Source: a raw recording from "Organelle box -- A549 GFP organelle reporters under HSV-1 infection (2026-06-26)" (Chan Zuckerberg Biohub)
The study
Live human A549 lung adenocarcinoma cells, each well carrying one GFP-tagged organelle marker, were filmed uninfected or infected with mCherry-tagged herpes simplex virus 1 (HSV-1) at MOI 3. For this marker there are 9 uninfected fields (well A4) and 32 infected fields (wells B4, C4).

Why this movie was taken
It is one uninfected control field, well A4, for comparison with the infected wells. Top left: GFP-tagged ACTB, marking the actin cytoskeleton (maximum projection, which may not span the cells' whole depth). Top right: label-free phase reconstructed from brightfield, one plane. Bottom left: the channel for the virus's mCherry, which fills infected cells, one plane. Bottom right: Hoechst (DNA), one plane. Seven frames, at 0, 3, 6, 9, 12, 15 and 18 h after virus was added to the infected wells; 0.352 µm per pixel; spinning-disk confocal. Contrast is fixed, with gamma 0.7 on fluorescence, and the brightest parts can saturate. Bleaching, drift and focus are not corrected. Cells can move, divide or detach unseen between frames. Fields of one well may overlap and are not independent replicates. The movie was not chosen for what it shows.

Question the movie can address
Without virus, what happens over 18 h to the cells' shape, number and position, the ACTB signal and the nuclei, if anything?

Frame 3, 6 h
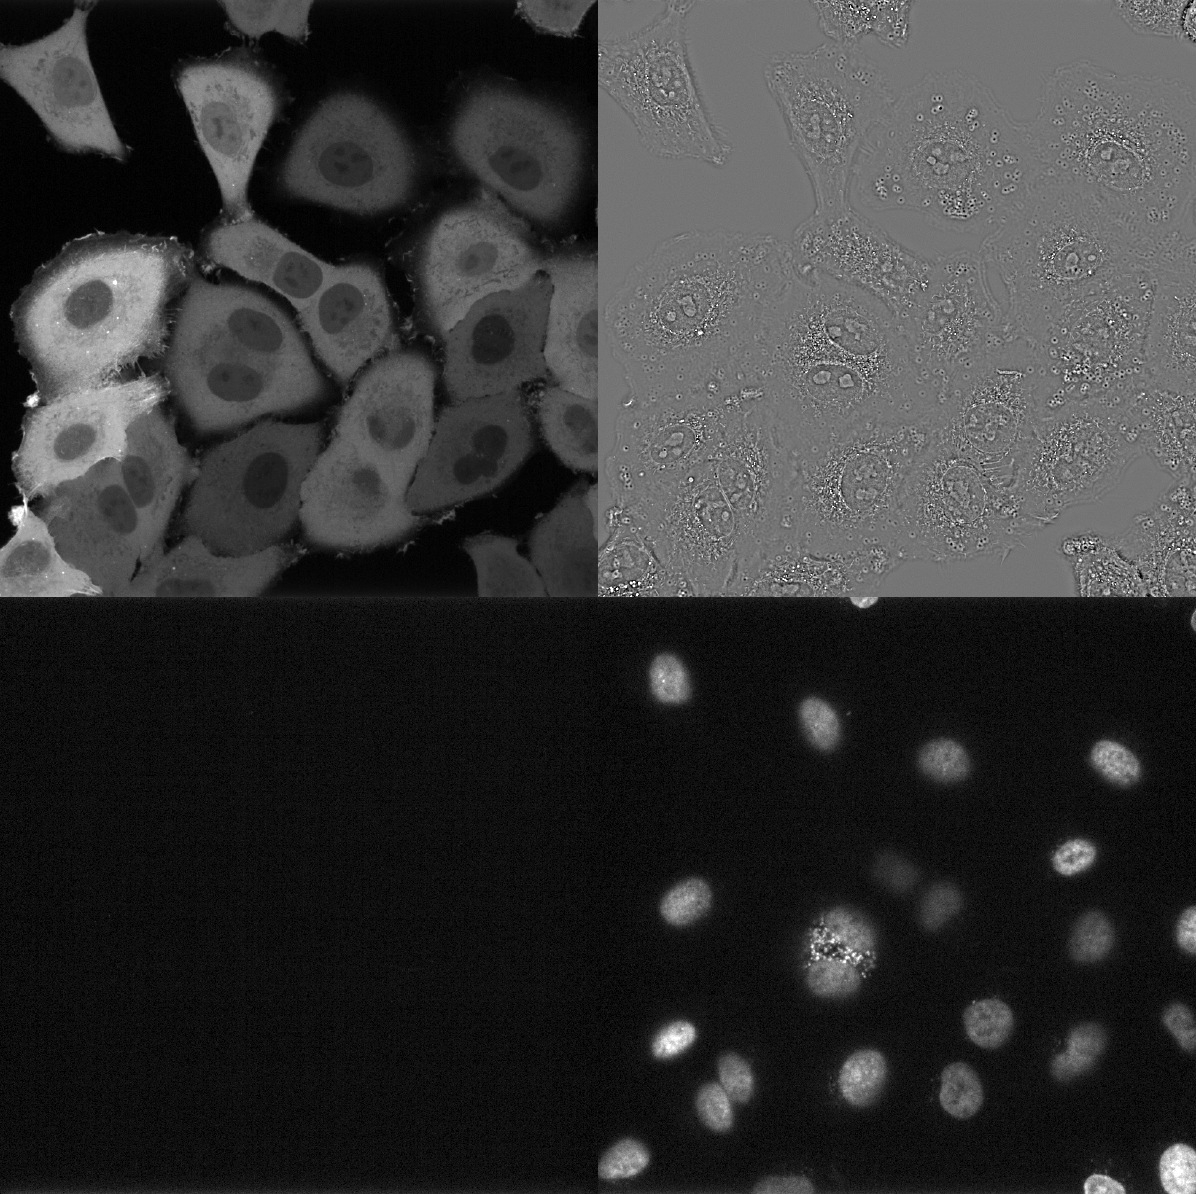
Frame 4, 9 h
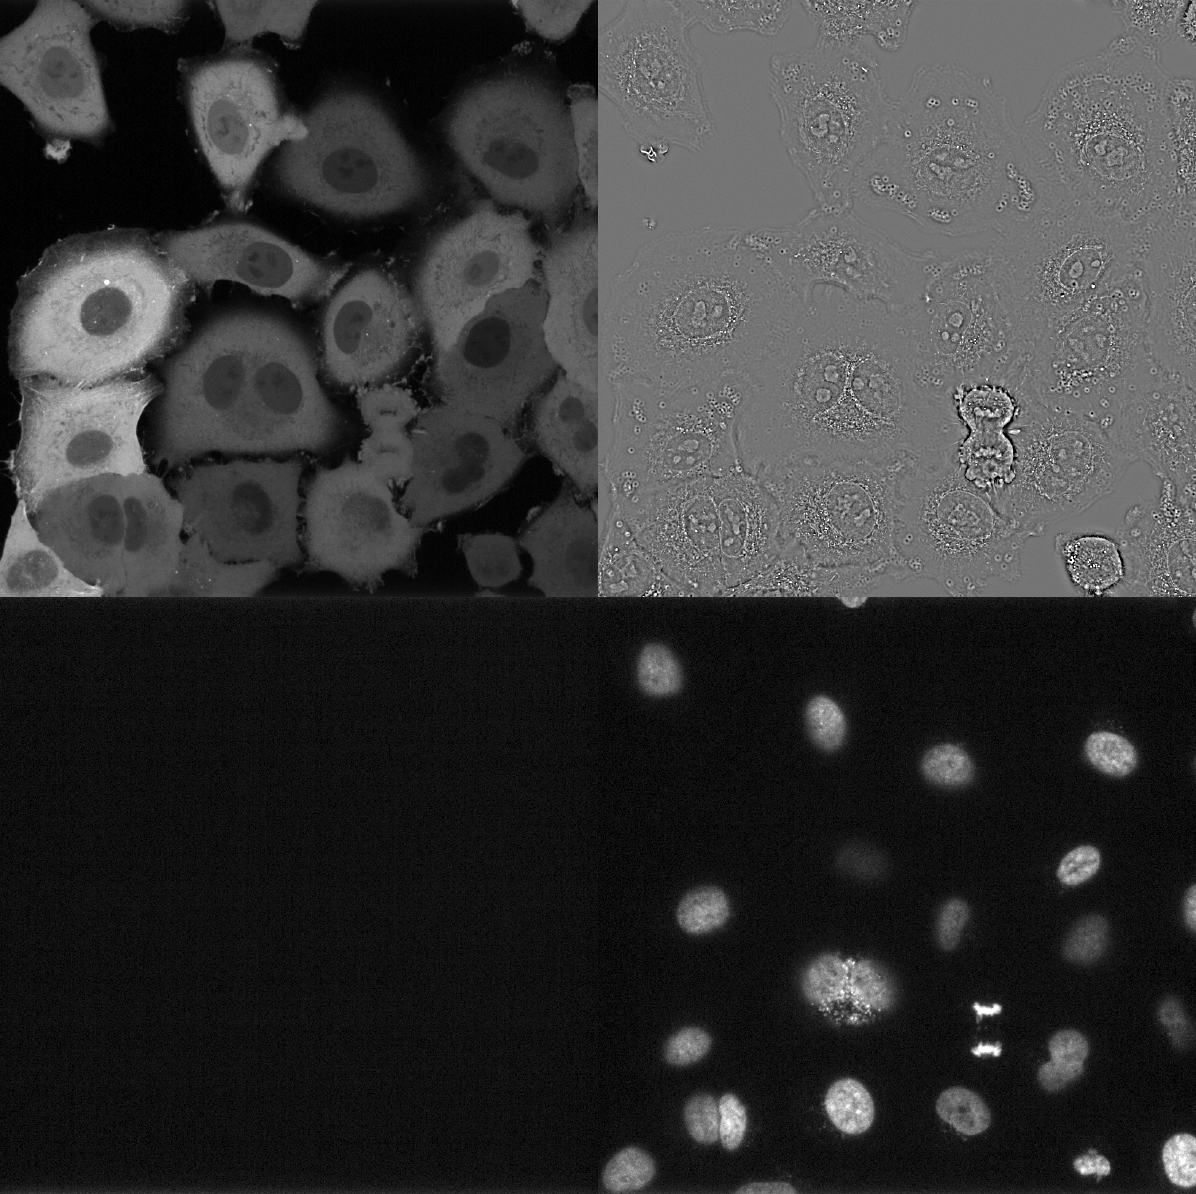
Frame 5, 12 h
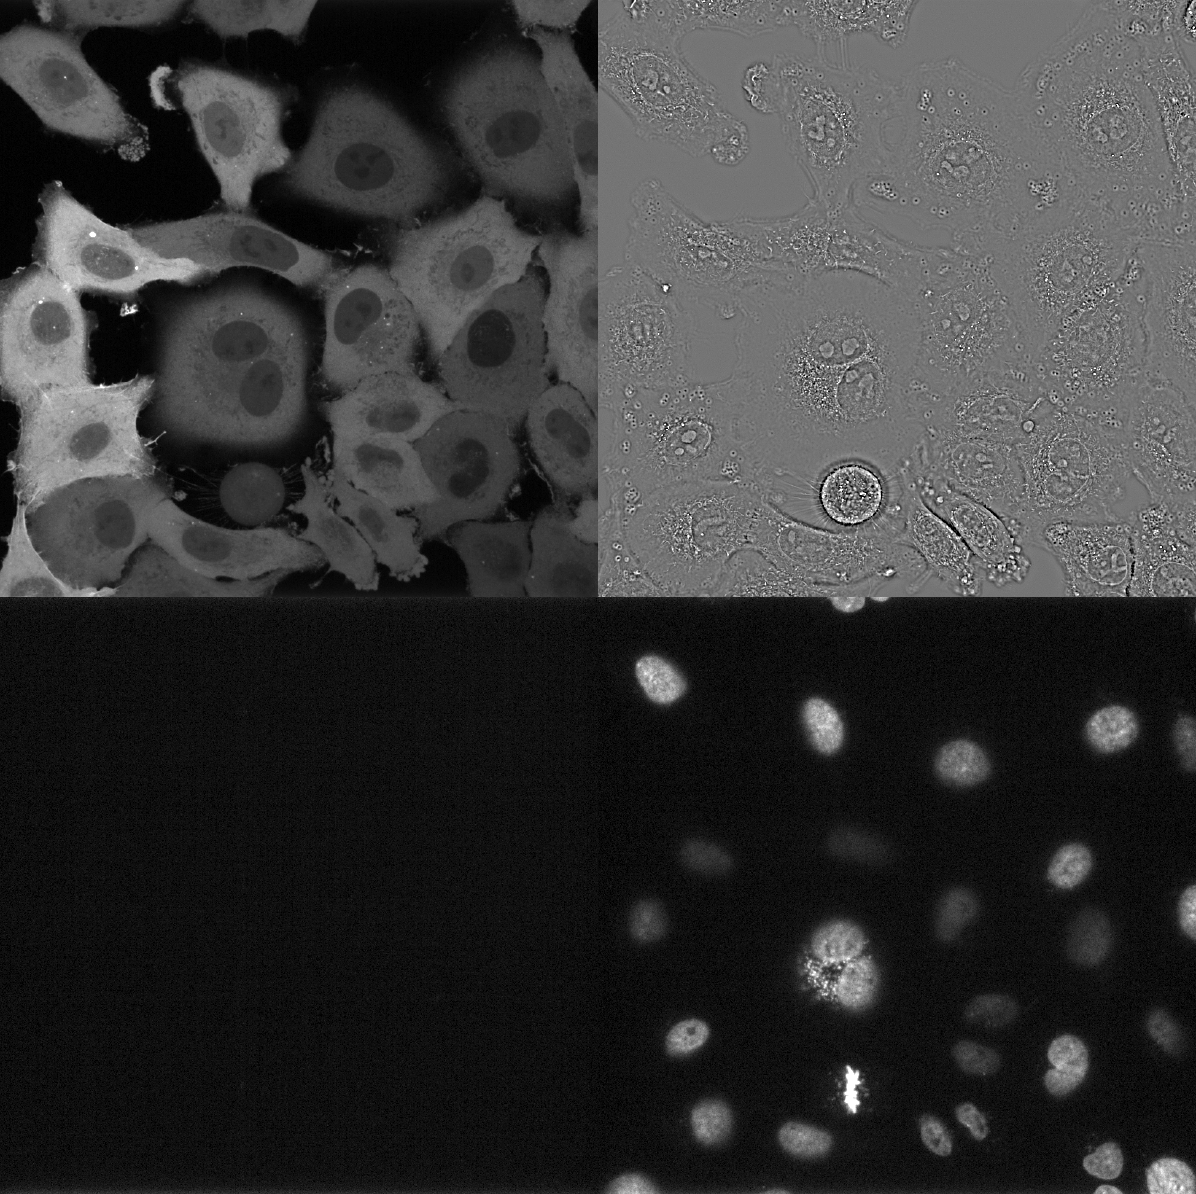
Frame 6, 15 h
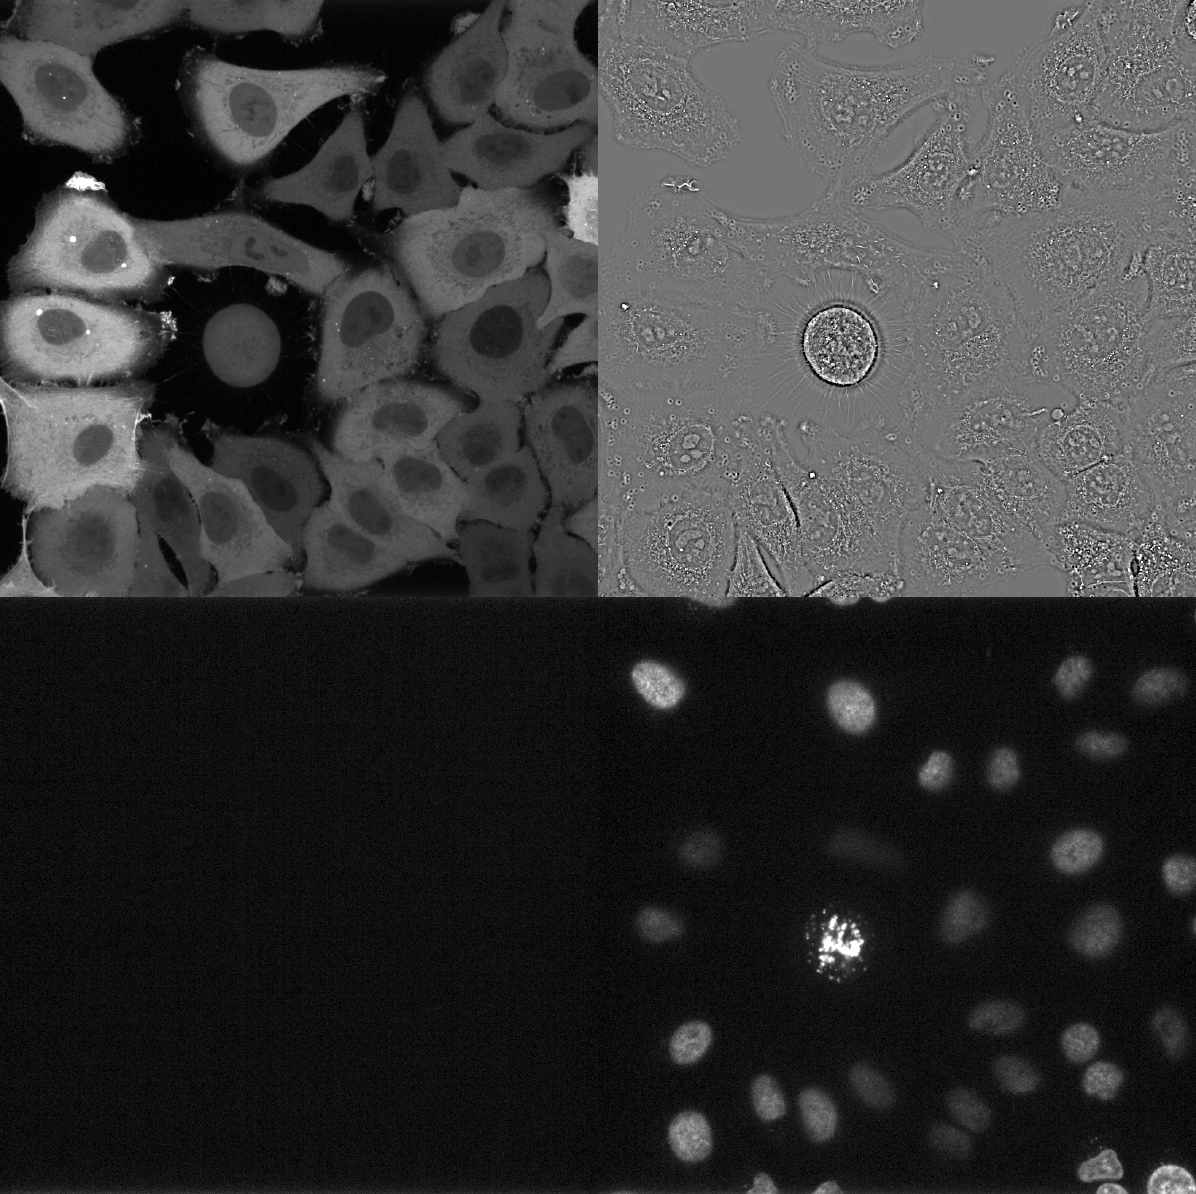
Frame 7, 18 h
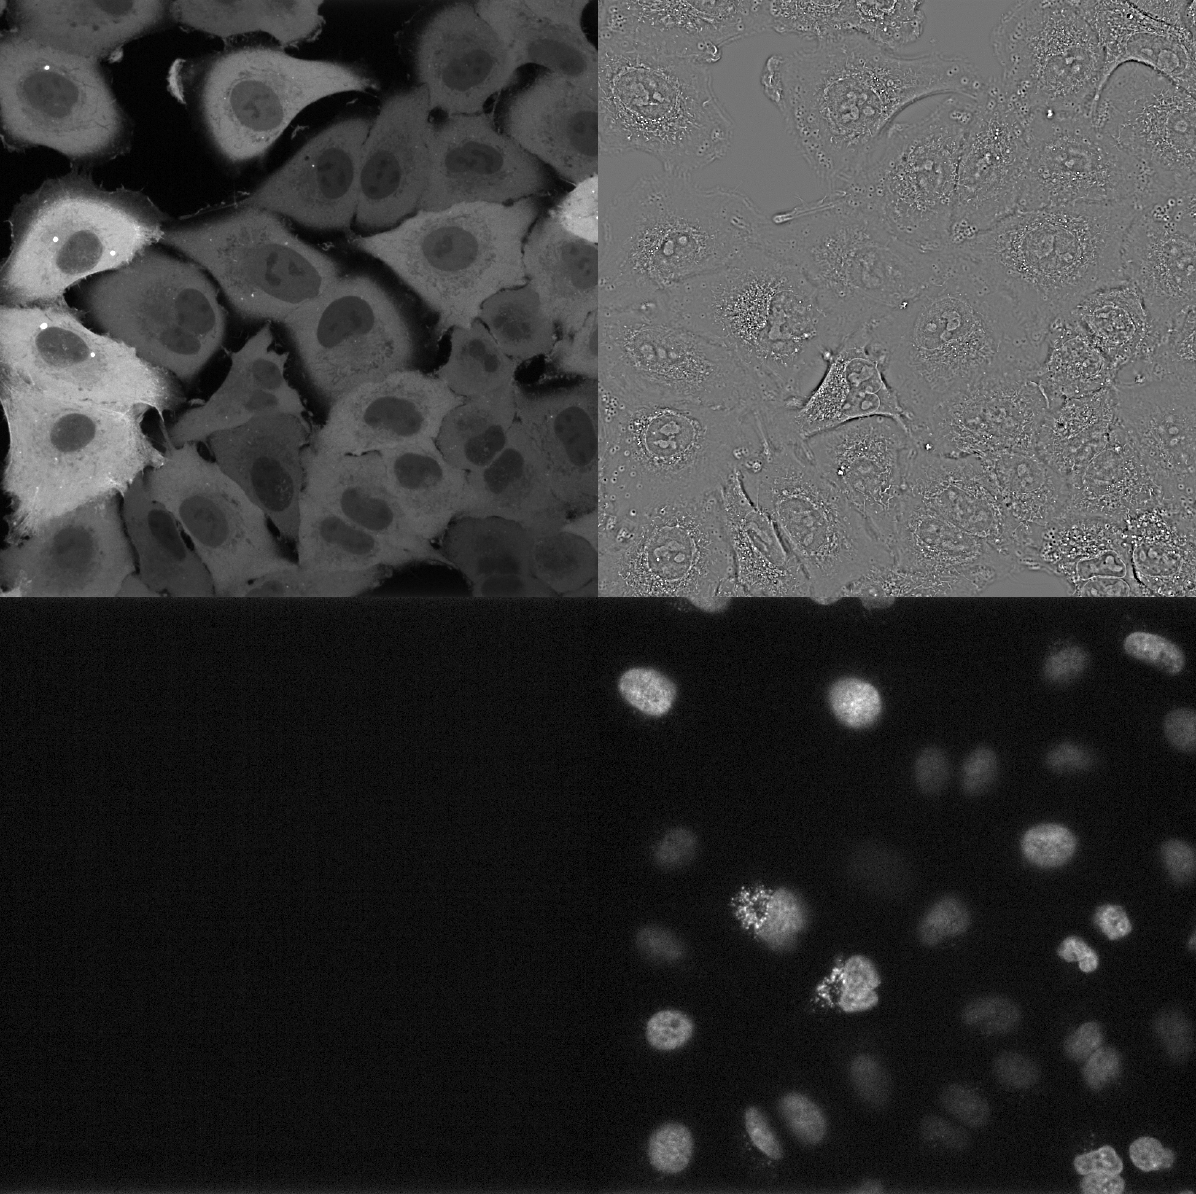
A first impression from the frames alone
A binucleate cell enters one shared mitosis and leaves two daughters with lobed or double nuclei. Frames: two separate interphase nuclei in one cell at 12 h, one sphere with scattered chromatin clumps at 15 h, and two respread cells at 18 h, each with a lobed or double nucleus and a share of the Hoechst puncta. Known: binucleate cells can enter mitosis with pooled chromosomes and extra centrosomes, and may then missegregate. Inference: the cell is probably tetraploid or higher, so this uninfected line would generate abnormal nuclei by itself. That matters because altered nuclear shape is a likely readout in the HSV-1 wells. The spindle and anaphase were not seen, and similar total Hoechst in one plane does not exclude exchange of single chromosomes.

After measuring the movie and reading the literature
Two-nucleus cell divides into two lobed-nucleus cells
In an uninfected dish, one lung cancer cell that had carried two nuclei for at least 12 hours rounded up with condensed DNA and, three hours later, was replaced by two cells whose nuclei were double or deeply lobed; this is one cell, and the split itself was not filmed.

What cannot be shown comes first. The spindle and anaphase were not filmed, chromosome loss or gain cannot be judged, and the last frame comes within three hours of division, so nobody can say whether the odd nuclei last. Everything below is one cell.

From 0 to 12 h the central cell holds two separate nuclei in one undivided cytoplasm. Each is of ordinary size, 231 and 242 µm², against 183-259 µm² for five single nuclei, so the cell probably carries about twice its neighbours' DNA. At 15 h it is one sphere with scattered condensed DNA. At 18 h two spread cells lie there. The upper has two touching lobes. The lower looks like two nuclei in the GFP projection but one notched mass in the Hoechst plane, so "double or lobed" is as far as the data go.

The lineage is well supported. The parent carried 27-37 Hoechst-positive spots outside its nuclei; the new cells carry 27 and 18, while the next cluster in that frame has 5. The mark is not exclusive, since earlier frames have clusters up to 16, and its count is not conserved. Hoechst divides almost equally, 920 and 863, against 1883 before.

Whether being binucleate caused the odd nuclei is open. Of nine other mitoses in the four uninfected fields, only two allowed both daughters to be assigned, and 4 of 4 had one nucleus, one indented. Against this, fresh daughters of a mother with one nucleus in A_4_1 are also lobed, and lobed interphase nuclei occur nearby. Ordinary early-G1 lobing therefore stays at about one in three. A multipolar or poorly clustered spindle is somewhat more likely, but untested: scattered 15 h chromatin also occurs in ordinary prometaphase cells, and sphere size does not show doubling (28.1 against 27.4 µm).

No other binucleate cell entered mitosis in three further fields. A_4_1 suggests where such cells arise: one new sister pair, and probably a second, becomes a binucleate cell by 12 h. All fields share one well and were dyed and illuminated, so stress is not excluded.

No paper accompanies the record. The nearest opened work shows a binucleate lung cancer cell, under fibre treatment, dividing by a multipolar mitosis into two daughters, and sister cells fusing back. Others show four anaphase masses merging into two cells and aneuploid daughters of binucleate cells. What remains is one ordinary case in uninfected A549, and a caution that lobed nuclei alone do not signal infection.

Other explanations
(a) The two 18 h cells have different parents: about 4%. Against it: granule clusters of 27 and 18 against a next largest of 5, position, Hoechst sum, and the vanished sphere.
(b) Normal, transient early-G1 lobing, unrelated to binucleation: about 35%. For it: lobed fresh daughters in A_4_1 from a mother with one nucleus, an indented control daughter, and lobed interphase nuclei nearby. Against it: 4 of 4 firmly assigned control daughters have one nucleus. Four is too few to exclude it.
(c) Two separate spindles kept the chromosome sets apart: about 5%; one central chromatin mass at 15 h argues against.
(d) Granules are micronuclei or damaged DNA: unlikely. They are fine, cytoplasmic and match granular texture in phase; dye-loaded or autofluorescent vesicles are an inference.
(e) Stress from Hoechst and light contributed: perhaps 25%; no undyed or unilluminated control exists, so it cannot be tested.
(f) The parent was two abutting cells: about 1%. A border is visible in another tight pair of the same movie and not here, and one sphere formed.
(g) Projection artefact: cytoplasm over a groove in the GFP maximum projection could make one lobed nucleus look like two. This is possible for the lower daughter, whose Hoechst is one notched mass, so 'double' is not claimed over 'lobed'. It could not create the rounding or the two cells.

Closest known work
Nearest: PMC4891019 (opened), LC-HK2 lung cancer and RPE-1 cells with chrysotile fibres. A binucleate LC-HK2 cell entered a multipolar mitosis and divided into two daughters; merging daughters leave bi- or multinucleate cells; sister cells fuse back into binucleate cells after 3-7 h. Same: binucleate lung cancer cell, two daughters, and the fuse-back route. Differs: fibre-treated, other line, much denser imaging. What is left as new: only that it is seen once in uninfected A549 in this dataset.
PMC3071733 (opened by passage): HK2 lung cancer cells with chrysotile; four anaphase daughters merged in telophase into two. Same end number; spindle labelled, fibre-treated.
PMC5355243 (opened by passage): binucleate bronchial and mesothelial cells give aneuploid daughters by bipolar or multipolar division; untreated mononucleate cells binucleate in 0.92% and 7.19% of divisions. Chromosomes counted; not A549.
PMC11287020 (opened): bipolar mitosis after genome doubling from about 10% (HeLa) to 80% (RPE1); my text search for A549 returned no passage.
PMC3208627 (opened by passage): 86-91% of binucleate HCT116, H1299 and HeLa cells enter mitosis.
PMC6721694 (opened by passage): spontaneous cytokinesis failure 0.3-0.4% in MGC-803 and MCF-7.
PMC6199859 (opened by passage): staurosporine-induced polynucleate A549 giants, not a significant fraction in untreated cultures; no single-cell mitosis in the passages read.

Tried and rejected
Sphere size as a ploidy measure: 28.1 against 27.4 µm for a single-nucleus neighbour, so it does not show doubling. Hoechst sums between cells as ploidy: focus makes similar-sized nuclei differ five-fold (133 to 660). Automatic areas of the lower daughter and second-threshold areas of the upper: masks leaked; a tighter disc cut the lower nuclei short. Solidity as a lobing measure: 0.928 for the upper daughter against 0.97 for two control nuclei, but the parent's smooth nuclei also gave 0.93-0.94 through mask leakage, so it failed its own control. Hoechst dip across the cleft: failed its positive control. Unmasked spot counts: nuclear texture gives 16 spots in another cluster at 18 h; masking nuclei reduced that to 5. The 15 h Hoechst sum: saturated. Infected fields: rounding confounds mitosis.

